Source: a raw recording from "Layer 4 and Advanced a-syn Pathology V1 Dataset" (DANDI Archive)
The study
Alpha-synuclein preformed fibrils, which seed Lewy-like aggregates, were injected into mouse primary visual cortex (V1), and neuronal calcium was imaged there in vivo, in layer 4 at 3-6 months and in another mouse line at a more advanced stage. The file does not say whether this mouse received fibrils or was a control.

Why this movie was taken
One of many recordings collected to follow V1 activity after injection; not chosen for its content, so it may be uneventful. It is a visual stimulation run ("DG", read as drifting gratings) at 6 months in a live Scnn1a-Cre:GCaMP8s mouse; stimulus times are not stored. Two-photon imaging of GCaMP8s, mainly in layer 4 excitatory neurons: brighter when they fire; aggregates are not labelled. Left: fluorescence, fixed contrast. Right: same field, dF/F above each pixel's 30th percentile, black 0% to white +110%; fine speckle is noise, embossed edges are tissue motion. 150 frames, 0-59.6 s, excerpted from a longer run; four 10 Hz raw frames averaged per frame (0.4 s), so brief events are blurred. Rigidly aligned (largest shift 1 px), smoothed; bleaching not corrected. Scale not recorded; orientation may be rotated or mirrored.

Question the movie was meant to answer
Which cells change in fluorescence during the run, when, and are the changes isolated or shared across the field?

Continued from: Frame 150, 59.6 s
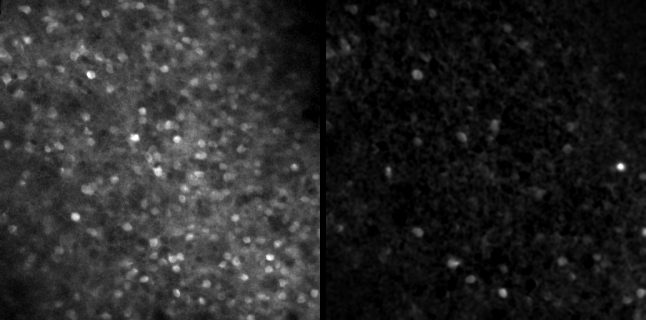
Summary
Mouse V1 layer 4 neurons, the main cortical target of visual thalamic input, take up calcium when they spike, and GCaMP8s brightens until that calcium is cleared. Activity started sparse, then passed continually between scattered neurons. One left-of-centre cell led until about 8.8 s, faded by 11.2 s and did not return. A lower-right neuron stayed strong from 24.8 s to about 36 s, a near-central one was at the display ceiling by 40.4 s, and a right-hand one stayed bright from 47.2 s to the end, probably through repeated spiking.

Calcium signal in the neuropil (labelled dendrites and axons) rose and fell about twenty times, by roughly 10-20%; the largest rises peaked at 11.2, 22.0, 24.4, 31.6, 36.4, 44.0, 51.6, 54.4 and 56.8 s. They are not evenly spaced, but their strongest rhythm has a 4.0 s period. Some collapsed within one 0.4 s frame. GCaMP8s in V1 halves in a median of 0.14 s once a grating ends (PMC10060165), so such speed does not by itself imply movement. Crescent or rim-like somata show that small tissue shifts accompanied several rises.

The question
Changes in individual cells are clear: neurons scattered across the field switch on and off at different times, and neighbours often differ. The active set at 0.0 s differs from that at 52.8 s, when bright, full somata stand in dark neuropil; at 59.6 s the right-hand neuron is still strong while its edge neighbour has become faint. A slow focus drift over the first 20 s or so may contribute to the early changeover.

Shared changes also occur, and part of them is probably visually driven. The 4.0 s rhythm carries about 16% of the neuropil's variance. The same period is the strongest in the three other grating runs compared (11-33%), including one from this mouse, but is absent from two spontaneous runs (2% or less). Sideways image motion shows no such rhythm. Much of the rest of the neuropil's variation tracks image contrast, so focus changes remain possible there. Individual cells follow the rhythm only weakly, so orientation tuning and arousal cannot be assigned without their timing. Nothing here shows an alpha-synuclein effect, because treatment is unknown and aggregates are unlabelled.

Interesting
First, the 4.0 s period fits a stimulus trial, such as the 2 s blank plus 2 s grating used in other V1 work (PMC10060165). The rhythm is relatively stronger toward the left and upper field than at the lower right, which could be retinotopic. Confidence in a visual origin is moderate to high, and low for retinotopy. Stimulus logs, pupil and running records, and a calcium-insensitive reference label would test both.

Second, a lower-left neuron roughly doubled its raw fluorescence between about 7 and 12 s and mostly stayed near the display ceiling afterwards, yet it is a dark spot in dF/F at 11.2 s. Prolonged firing probably raised its reference baseline, so dF/F understates it. I am fairly sure of the change, not its cause; spike inference on the full run with a quiet-period baseline, plus treatment identity, would test for abnormal excitability.

Third, an upper-left neuron is a dark spot at 36.4 s yet strongly active at 52.8 s. Always-high calcium therefore cannot explain every dark soma; at 36.4 s this cell was near its own quiet level, so intermittent firing suffices. Confidence is high for the switch and low for any suppression during shared rises. Neuropil-corrected traces across many rises would test it.

